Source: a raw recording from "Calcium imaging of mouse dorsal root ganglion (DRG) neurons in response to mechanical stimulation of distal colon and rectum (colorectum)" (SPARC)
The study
The authors keep DRGs connected to the colorectum ex vivo in warm Krebs solution, stimulate the colorectum mechanically (distension, mucosal shear) and then chemically, and record which sensory neurons respond and where they lie in thoracolumbar and lumbosacral ganglia.

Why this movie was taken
It is one of many recordings made to survey ganglia, stimuli and mice, and may be uneventful. It shows the L1 DRG of a 20-week male mouse, zymosan group. The file name indicates mucosal shear (fluid flow along the colorectal lining); 'Lyr2' probably means a second focal layer. VGLUT2 sensory neurons express GCaMP6f, brighter when calcium rises; only a small share serve the colon. Widefield. Top: fluorescence as deposited, reduced in size. Bottom: the same field aligned, showing each spot's rise over baseline relative to its surroundings (black none, white 4%), lightly smoothed; it hides field-wide changes, and focus shifts, movement, debris or dust can light it up. 175 frames, listed as 0 to 34.8 s (about 0.2 s apart), one kept in 12, so brief events may be missed. Stimulus onset and scale are not recorded; the record's pixel size and frame rate do not fit this file.

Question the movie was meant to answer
Do any neurons in this ganglion change their calcium signal during the mucosal shear recording, and if so, which and when?

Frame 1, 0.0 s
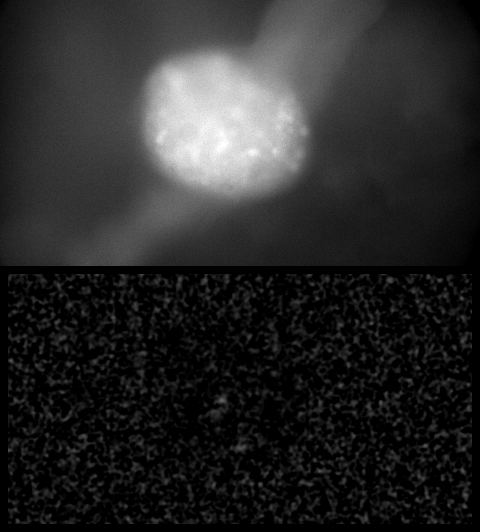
The L1 dorsal root ganglion is a packed cluster of sensory cell bodies on a nerve, seen here as an oval with paler nerve or root trunks leaving at opposite ends. Each neuron sends one axon branch to the periphery and another to the spinal cord. The few that serve the colon can carry mechanical signals from its wall: shear would open mechanosensitive channels in their endings, action potentials would travel to the ganglion, and spikes invading the soma would open voltage-gated calcium channels, brightening GCaMP6f. The test is whether flow along the lining does this in any L1 cell; zymosan, an inflammatory agent, may have sensitised these endings.

At this moment the ganglion looks close to rest. Clustered bright somata near one nerve exit and in the mid-ganglion stand out against a diffuse glow from out-of-focus cells, but steady brightness reflects indicator content and focus as much as calcium, so it does not mark them as active. Relative to baseline, only a faint patch over the bright mid-ganglion cells and a weaker one near the ganglion's lower margin rise barely above noise. These could be slight calcium elevations, perhaps decaying from earlier firing, or small movement of bright cells; one frame cannot tell.

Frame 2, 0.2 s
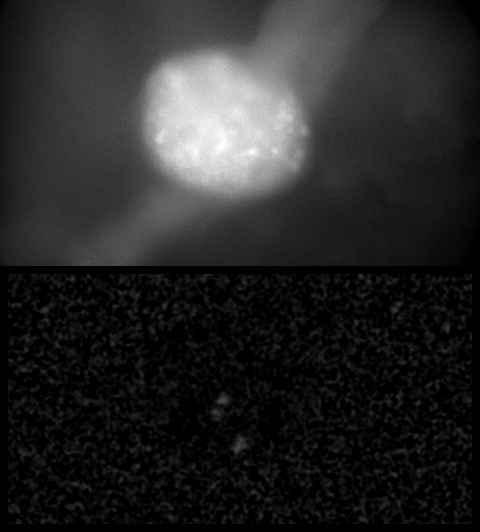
A few spots in the ganglion keep a weak local rise, but no neuron clearly switches on. The patch over the bright mid-ganglion somata shows as two adjoining spots, the stronger slightly lower than before (about 1.2% to 1.0%), and the one near the lower margin holds at about 0.9%, all in the same places. They stand out better because the grain around them fades, not because calcium has climbed.

Their persistence makes random noise less likely. Low-rate firing in two or three neurons, or calcium being slowly cleared after earlier spikes, could hold GCaMP6f slightly above baseline. The somata are no sharper than a moment ago, so a focus change has no support here, though a very small sideways shift between the two views cannot be ruled out as a contributor. The bright cells near the nerve exit show no distinct rise, so a shear response is not established.

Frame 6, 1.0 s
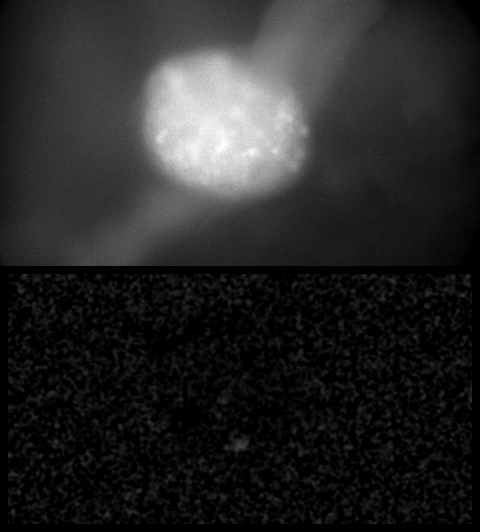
The two adjoining mid-ganglion spots lose their small rise over this interval, fading stepwise until they barely exceed the grain, while the spot near the lower margin weakens only slightly and stays in place. If these are neurons, the mid-ganglion pair is probably returning to baseline after firing that began before the recording, as pumps and mitochondria clear calcium from the cytosol and GCaMP6f releases it. The lower cell would then be clearing calcium more slowly or still firing at a low rate.

The unequal decline makes a uniform focus change less likely, though tissue tilt or slight settling could still move somata at different depths in and out of focus. The faint patches outside the ganglion did not persist, so they were probably noise.

No new soma brightens, including the cells near the nerve exit, so there is still no sign of a response to shear starting.

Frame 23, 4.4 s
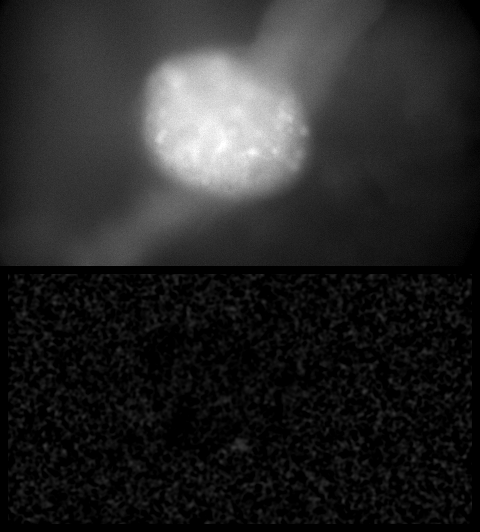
The cell near the lower margin holds its small calcium elevation for most of this interval and has lost about half of it by the end. Its signal does not simply decay: it peaks at about 1.2% around 1.6 s, stays near 1% to 3.4 s and then falls to about 0.65% at 4.4 s. That weakens my earlier suggestion of slow clearance alone. A neuron firing sparsely, with each few spikes topping up calcium before pumps remove it, would fit better. The rise itself is clear of the noise, but its fluctuations are not.

One mid-ganglion spot returns to about 0.9% at 3.2 to 3.4 s and has mostly faded by 4.4 s, so it too may be flickering rather than purely recovering. A faint patch just inside the upper margin lasts from about 3.6 to 4.2 s, at only 0.6%. A few spikes in a neuron there could do this, but so weak and short a rise does not establish it. No cells turn on together or stay on, so no shear response is evident.

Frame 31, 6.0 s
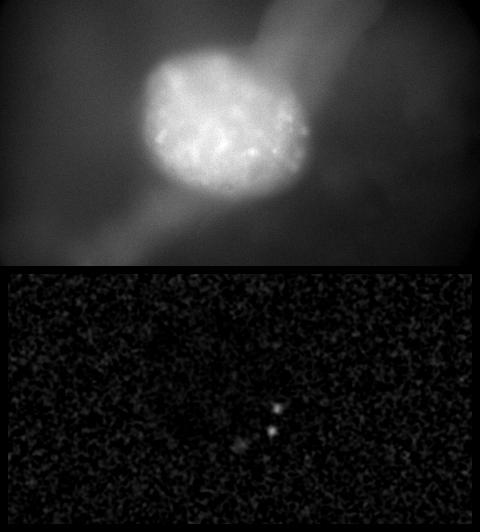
Two neighbouring neurons on the nerve-exit side, below the bright cluster, now show the first clear calcium rises of the recording. The upper one appears faintly at 5.0 s and both are visible at 5.2 s. They dip together at 5.4 s, then climb by 5.8 s to about half the display range or more at 6.0 s. A small initial rise followed by a larger one suggests a few spikes and then a stronger burst, with calcium entering the soma faster than pumps clear it.

Their close timing suggests shared input, probably from endings in the same stretch of stimulated tissue; coupling between neighbouring somata through satellite glia is another possibility. Mucosal shear could be that input, but its onset is unknown. Movement is less likely, because other bright somata nearby do not light up, though a local shift of these cells is not excluded.

The lower-margin cell fades to near noise and weakly returns by 5.8 s, consistent with intermittent firing.

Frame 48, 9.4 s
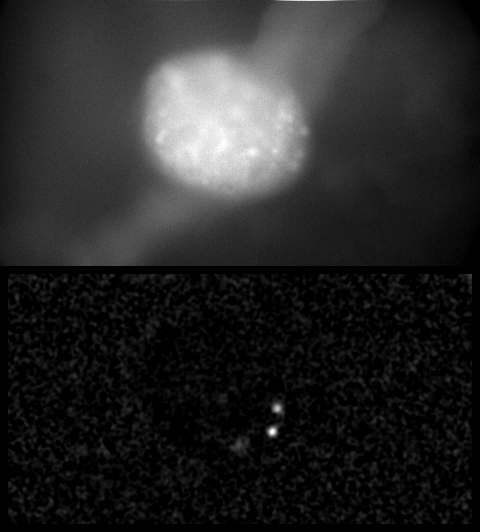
The two neighbouring neurons on the nerve-exit side stay active, and their calcium rises and falls together rather than decaying after one burst. Both remain raised at 6.6 s, fall to a trough at 7.6 s without reaching baseline, then climb again to 9.4 s, when the lower cell nears the top of the display range and the upper is weaker. Renewed firing before pumps had finished clearing the first calcium load would explain this, with the lower cell probably firing more. Sustained or repeated shear could drive such firing, but so could spontaneous activity in sensitised neurons.

The lower-margin cell's weak signal follows the same course: gone from 7.2 to 8.2 s, back by 8.8 s. That weakens my case for independent sparse firing. A small tissue shift could in principle make three cells dip together, but the ganglion moves by only a few per cent of a soma's width here, out of step with the dip, and keeps its sharpness. A drive shared by all three, such as flow or a contraction of the colon wall, is therefore the better guess. No other neuron clearly joins.

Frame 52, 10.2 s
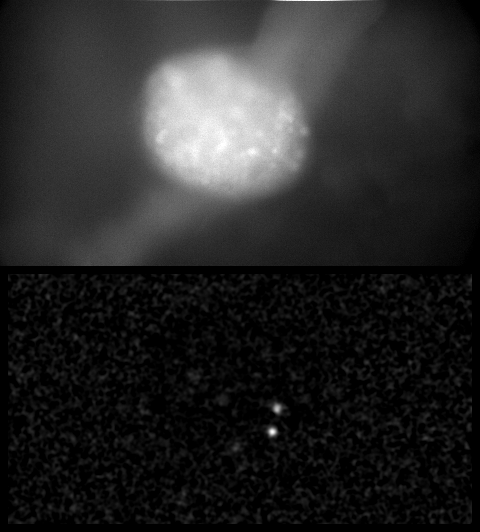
The two neighbouring neurons on the nerve-exit side hold their calcium high through this interval, the lower one still near the top of the display range and the upper one weaker, with no clear new rise or fall in either. The pair's signal dropped within about a second after 6.6 s, so if that drop was calcium clearance, holding level now probably means that spikes keep admitting calcium about as fast as pumps remove it. Slower clearance after a larger load could also contribute.

The lower-margin cell behaves differently: its weak signal peaks near 9.4 s and then fades, leaving only a trace by 10.2 s. If it shares a drive with the pair, it is the more weakly driven or the quicker to fall silent. A mid-ganglion spot, at the site seen in the opening seconds, reappears from about 9.6 s at up to 0.8% and is fading by 10.2 s, so it could be another neuron firing a few spikes. Strong activity remains confined to two cells, consistent with sparse colonic innervation, though not proof of a shear response.

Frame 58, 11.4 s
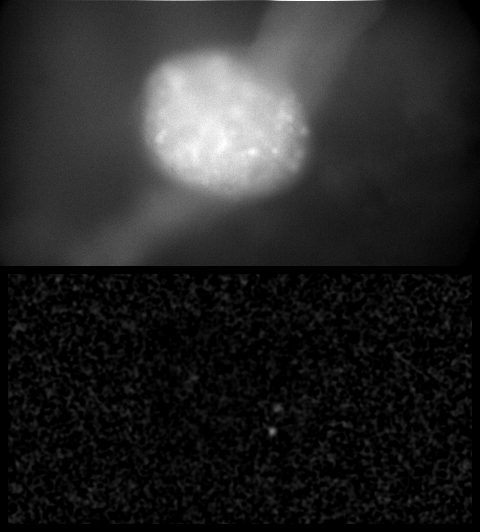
The two neighbouring neurons on the nerve-exit side have probably stopped firing, or nearly so, and are clearing the calcium they held. Both begin to fade from about 10.4 s and decline together, passing half their plateau within about 0.2 s of each other near 11.1 s. By 11.4 s each is at roughly two fifths of it, the lower near 1.5% and the upper near 1.0%. With few new spikes to open voltage-gated channels, pumps and mitochondria would lower cytosolic calcium and GCaMP6f would dim as it releases its own. This prompt fall suggests that ongoing spikes, rather than slow clearance, sustained the preceding plateau.

Their near-simultaneous decline again fits a shared input ending or adapting, possibly shear, though its timing is unknown. A slow focus drift could also dim both, but the somata keep their positions and sharpness in the fluorescence image, which favours calcium.

The lower-margin cell's trace disappears by about 10.8 s. A second mid-ganglion site, separate from the earlier one, shows a weak rise from 10.4 to 11.4 s, peaking under 1%, perhaps a few spikes in another cell.

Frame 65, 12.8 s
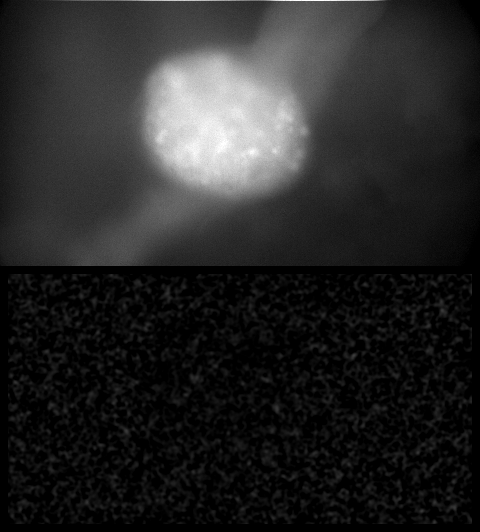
The two neighbouring neurons on the nerve-exit side go on clearing their calcium and are close to baseline, though not quite there, by 12.8 s. The lower cell, earlier the stronger, fades from about 1.5% to the edge of the grain by 12.4 to 12.6 s. The upper cell holds at about 1.0% until 12.0 s before sinking to about 0.6% at 12.4 to 12.8 s. Most of the plateau has gone in about two seconds, as expected if firing had largely stopped and pumps emptied the cytosol while GCaMP6f released its calcium.

The upper cell's pause in its decline suggests a few last spikes; slower extrusion of calcium would prolong the fall but would not by itself halt it. That unequal ending also argues against a single movement dimming both.

No other neuron clearly rises. A shared input that ended or adapted still fits, but without a recorded shear onset it cannot be called a shear response.

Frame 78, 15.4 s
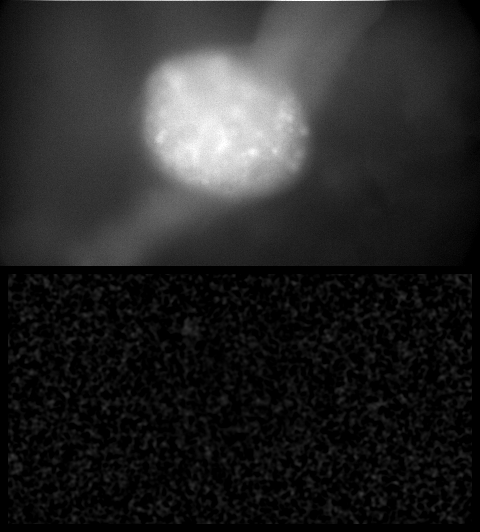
The ganglion is nearly quiet over this interval as the two nerve-exit neurons lose the last of their calcium. Both keep a residue of about 0.4%, the lower until roughly 13.8 s and the upper still faintly at 15.4 s, with no renewed rise in either, and the lower-margin cell does not return. Such a tail fits slow final clearance or an occasional spike. Their endings are probably no longer driving enough spikes to load the somata further. Either the input stopped or the endings adapted to it, and without a stimulus record these cannot be separated.

The mid-ganglion spot returns for about a second around 14 s, reaching only 0.7 to 0.8%, at the site that showed at the start and near 9.8 s. Repeated weak rises in one place suggest a sparsely firing neuron more than noise, but do not prove it. At 15.4 s a faint patch appears just inside the upper margin, where one showed near 4 s. It could be the start of calcium entry in a neuron there; the somata are no softer, so a focus change is not evident.

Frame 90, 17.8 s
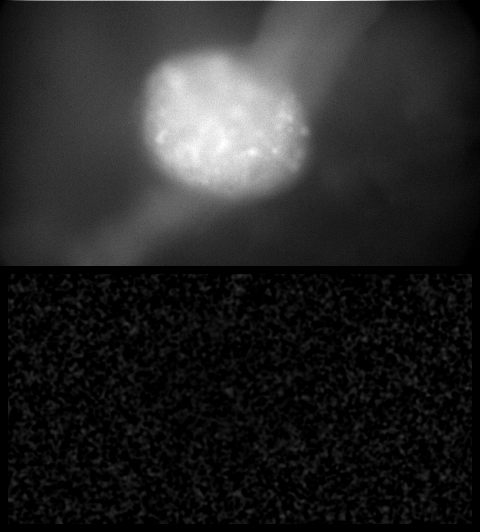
The ganglion stays quiet, with no neuron showing a sustained calcium rise. The patch just inside the upper margin peaks at 15.6 s, at only about 0.55%, and is gone by 16.2 s. It lies where a similar weak rise showed for about half a second near 4 s, so a neuron firing a spike or two is possible, but the signal is too close to noise to count as established activity.

The lower nerve-exit neuron has been near baseline for about four seconds, while the upper loses its last faint residue only around 16 to 17 s. Neither has shown a new rise, and the gap is already longer than the trough of about a second between their earlier rises. That makes this more than a pause within the same episode: the drive to them has probably ended, or their endings have adapted to it. If shear is still flowing, it is no longer evoking enough spikes to load these somata detectably. If it has not yet begun, the earlier episode was spontaneous. The recording cannot separate these.

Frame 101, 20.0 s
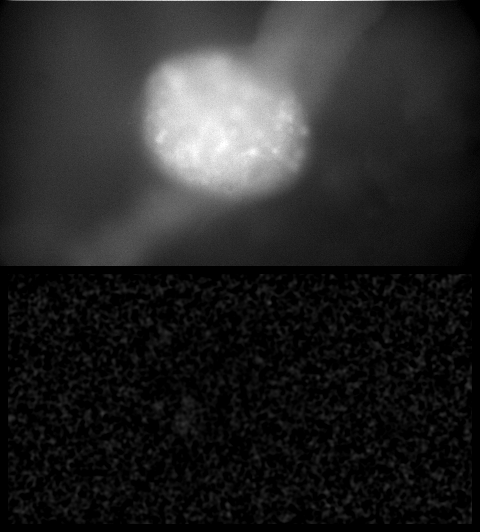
Weak, slow rises are developing on the side of the ganglion away from the two earlier responders. A bright soma at the margin there has crept up since about 16 s and reaches about 0.6% by 18.6 and 20.0 s. A diffuse patch among the bright mid-ganglion somata is faintly visible from about 19.0 s, holds near 0.5% and is a little broader at 20.0 s. Both have outlasted the flicker of neighbouring views, though they remain far weaker than the pair's rise. Neurons starting to fire slowly could look like this, the diffuse one because its light spreads through overlying cells.

Gradual tilt of the ganglion is at least as likely. No abrupt shift or loss of sharpness accompanies the rises, but their slow, joint start over locally bright tissue is what a small change in depth would produce.

The two earlier responders show no renewed rise, so nothing suggests their drive has resumed. The new sites are candidates for activity only, with no demonstrable link to shear.

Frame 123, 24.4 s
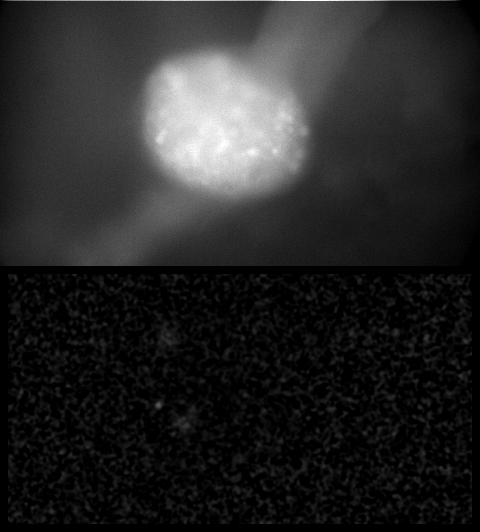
Three sites on the side of the ganglion away from the earlier responders now show weak, slowly developing rises that could be calcium entry. The bright soma at the margin climbs most steadily, from about 0.6% to 1.0% by 24.4 s, and is a distinct compact spot from 20.8 s onward. The diffuse mid-ganglion patch persists at about 0.5 to 0.6%, and a faint patch near the upper margin becomes clearer from 23.0 s, reaching a similar level. Low-rate firing could produce such gradual loading if spikes admit calcium slightly faster than pumps remove it; the diffuse patches would fit deeper somata.

However, slow, roughly parallel rises on one side also fit gradual tilt or drift, especially at a bright cell's edge, and the far side does not lose sharpness as a neuron-independent check would require. The two earlier responders remain at baseline, so this is not renewed drive to them, and a shear response remains unproven.

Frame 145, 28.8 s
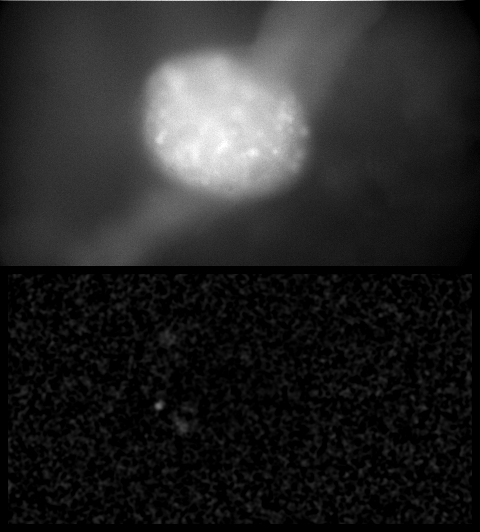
The three weak sites on the side away from the earlier responders persist, and nothing here looks like a burst of firing. The compact spot over the bright marginal soma goes on strengthening, from about 1.0% to 1.5%. The diffuse mid-ganglion patch dips around 25.8 to 27.0 s and jumps to about 1.1% by 27.6 s, while the patch near the upper margin stays faint.

If these are neurons, tonic low-rate firing would have to keep admitting calcium about as fast as, or slightly faster than, pumps remove it. However, the whole ganglion shifts at about 27.2 s by a few per cent of a soma's width, the largest quick movement so far, and the diffuse patch's jump follows at once. I therefore favour movement or drift for the two diffuse patches. The marginal soma was climbing well before the shift and does not jump with it, so it remains the best candidate for activity, though its bright edge makes it vulnerable too.

The earlier pair stays at baseline straight through the same shift, which strengthens the view that its earlier rises were calcium. No new neuron joins, so there is still no demonstrable shear response.

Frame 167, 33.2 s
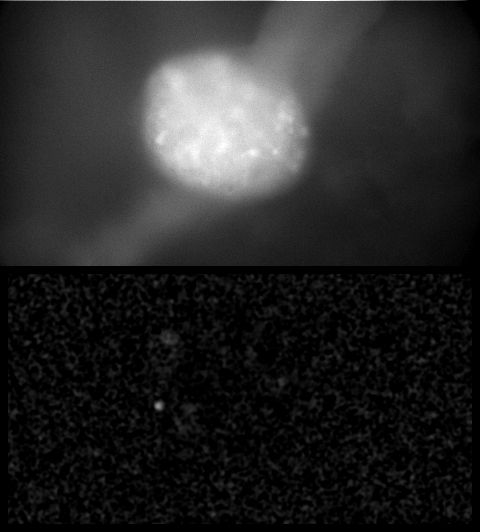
The bright marginal soma on the side away from the earlier responders goes on rising, from about 1.5% to 1.9%, while the diffuse mid-ganglion patch peaks at about 1.3% at 29.2 s and then weakens to about 0.5%. The patch near the upper margin strengthens to 0.9%, and a second spot beside the marginal soma appears from about 30.6 to 31.8 s, near 1%, then fades. If the marginal soma is a firing neuron, its calcium has built up over about 16 s, suggesting low-rate tonic firing that admits calcium slightly faster than pumps clear it, unlike the earlier pair's second-scale rises and falls.

The different courses argue against one uniform drift behind all the sites. However, the ganglion is still creeping sideways, much of the far side brightens slightly, and a bright soma at the opposite edge dims. That see-saw is what a slow tilt would produce, so the marginal cell remains only a candidate.

A faint spot over the bright cells near the nerve exit shows around 33.2 s, too weakly to count. The earlier pair stays at baseline, so there is no sign of its drive returning.

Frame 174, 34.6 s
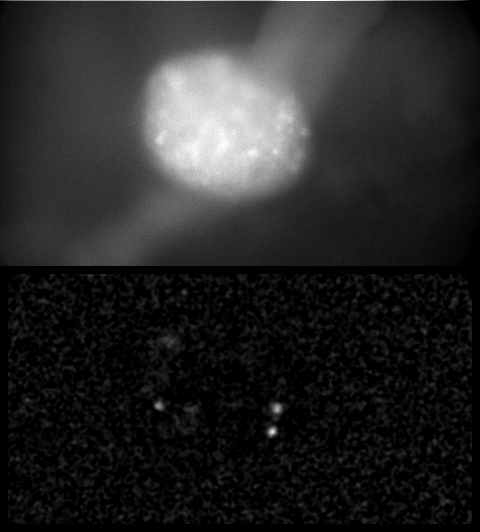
The two neighbouring neurons on the nerve-exit side are loading calcium again, in the same two cells, after about 20 s near baseline for the lower and about 17 s for the upper. Both are at noise at 33.6 s, appear faintly together at 34.0 s and climb in each view to 34.6 s, the lower again becoming the stronger. They pass half their earlier peak within one sampling interval of each other, near 34.2 s. A burst of spikes admitting calcium faster than pumps remove it fits this rise.

The repeat makes shared input, or coupling between the cells, more convincing. Movement is unlikely, because the ganglion holds still as they rise and brighter somata nearby do not light up with them. My 17.8 s suggestion that their drive had ended or adapted now needs correcting: these neurons were only paused and could still respond. Intermittent shear or spontaneous bursting could drive both episodes.

The marginal soma on the far side stays level at about 1.8 to 1.9% without joining, and a faint spot beside it, seen earlier near 31 s, returns around 34.0 to 34.4 s and fades. Only the pair responds convincingly, and without a stimulus record the cause stays open.

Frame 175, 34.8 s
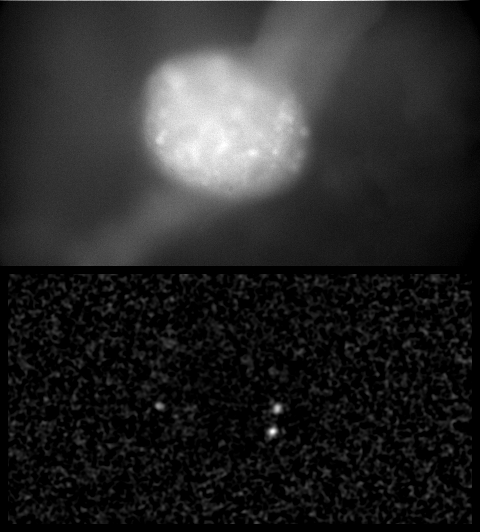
The two nerve-exit neurons are still loading calcium as the recording ends. Both are higher than at 34.6 s, the lower at about 3.2% and the upper at about 2.6%, close to their first-episode peaks, so spikes are probably still admitting calcium faster than pumps remove it. Their second episode is cut off before its peak or decay can be seen.

On the opposite side nothing really changes in this one view. The marginal soma holds at about 1.8%, and the diffuse mid-ganglion and upper-margin patches keep roughly their earlier weak levels; they are only harder to see because the grain is coarser in the last view, as it was in the first. The somata are no crisper and do not move, so this view neither supports nor removes the drift explanation for those sites, and the marginal soma stays uncertain.

Two neighbouring neurons therefore respond convincingly, from about 5 to 12.8 s with a faint tail after that, and again from 34.0 s. Whether shear drove them remains undetermined without its onset.

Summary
Sensory neurons of the L1 ganglion carry signals from peripheral endings to the spinal cord. When spikes invade a soma, calcium enters and GCaMP6f brightens; pumps and mitochondria then clear it. Most of the ganglion stayed near baseline. Weak mid-ganglion and lower-margin signals, about 1% or less, came and went until about 15 s, the lower-margin one partly in step with the main responders. Two neighbouring neurons on the nerve-exit side began loading calcium at 5.0 to 5.2 s, dipped near 7.6 s, rose again by 9.4 s, held to 10.2 s and lost most of it by 12.8 s, with a faint tail to about 14 s in the lower cell and 17 s in the upper. This fits repeated firing that ended, followed by clearance. After 17 to 20 s of quiet they rose together from 34.0 s and were still climbing at the end. From about 16 to 19 s, weak slow rises appeared at three sites on the opposite side. The ganglion crept sideways late on, the mid-ganglion patch jumped just after a small shift at 27.2 s, and the far side brightened while a cell at the opposite edge dimmed, so slow tilt probably explains the diffuse ones. A bright marginal soma rose steadily to about 1.9% and remains uncertain.

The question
Partly answered. Two neurons very probably change their calcium signal: the neighbouring pair on the nerve-exit side, from about 5 to 12.8 s and again from 34.0 s. The 6.0 s and 34.8 s frames show both raised at the same places, and the 17.8 s frame shows them at baseline. The largest quick tissue shift, at 27.2 s, did not light them. The marginal soma on the opposite side, raised at 24.4 and 34.8 s, is only a candidate. No broad recruitment appears, though brief or deep activity could be missed. The movie cannot show that shear caused the rises, because its onset is unknown, nor that these cells serve the colon. The same two sites also light up together in the other three recordings of this ganglion that were examined, two of them probably distension and one shear, at differing times, so the activity is not specific to shear. The listed time base is also uncertain.

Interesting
1. The pair rises and falls together in two episodes here and in the three companion recordings. Their endings may share a stimulated patch of tissue, or the somata may be coupled, directly or through satellite glia. Chemical inflammation of the mouse colon raised neuron-neuron coupling from 0.7 to 12.1% of DRG neurons and strengthened glial coupling (PMC4602093). Here the two centres lie about three apparent soma widths apart, so simple contact is not obvious. I am sure of the synchrony, unsure of the cause. Faster imaging, colonic retrograde tracing and gap-junction block would help separate these.

2. The pair pauses for 17 to 20 s and then responds again, and it is active in both shear and distension recordings. In mice, afferents answering both stretch and mucosal contact are reported only in the pelvic pathway, not the splanchnic one that reaches L1 (PMC6288476). Stretch-sensitive endings driven by colon contractions, or spontaneous bursting, are therefore as plausible as shear. I am fairly sure of the recurrence, unsure of the drive. Recordings with logged flow and pressure, no-flow periods and the colonic nerve cut would test it, with vehicle-treated mice to assess zymosan's role.

3. The marginal soma rises slowly over about 16 s or more. This could be tonic firing in a slowly adapting neuron, but my confidence is low because its bright edge is sensitive to tilt. A calcium-insensitive reference label, or electrical recording from that cell, would decide.

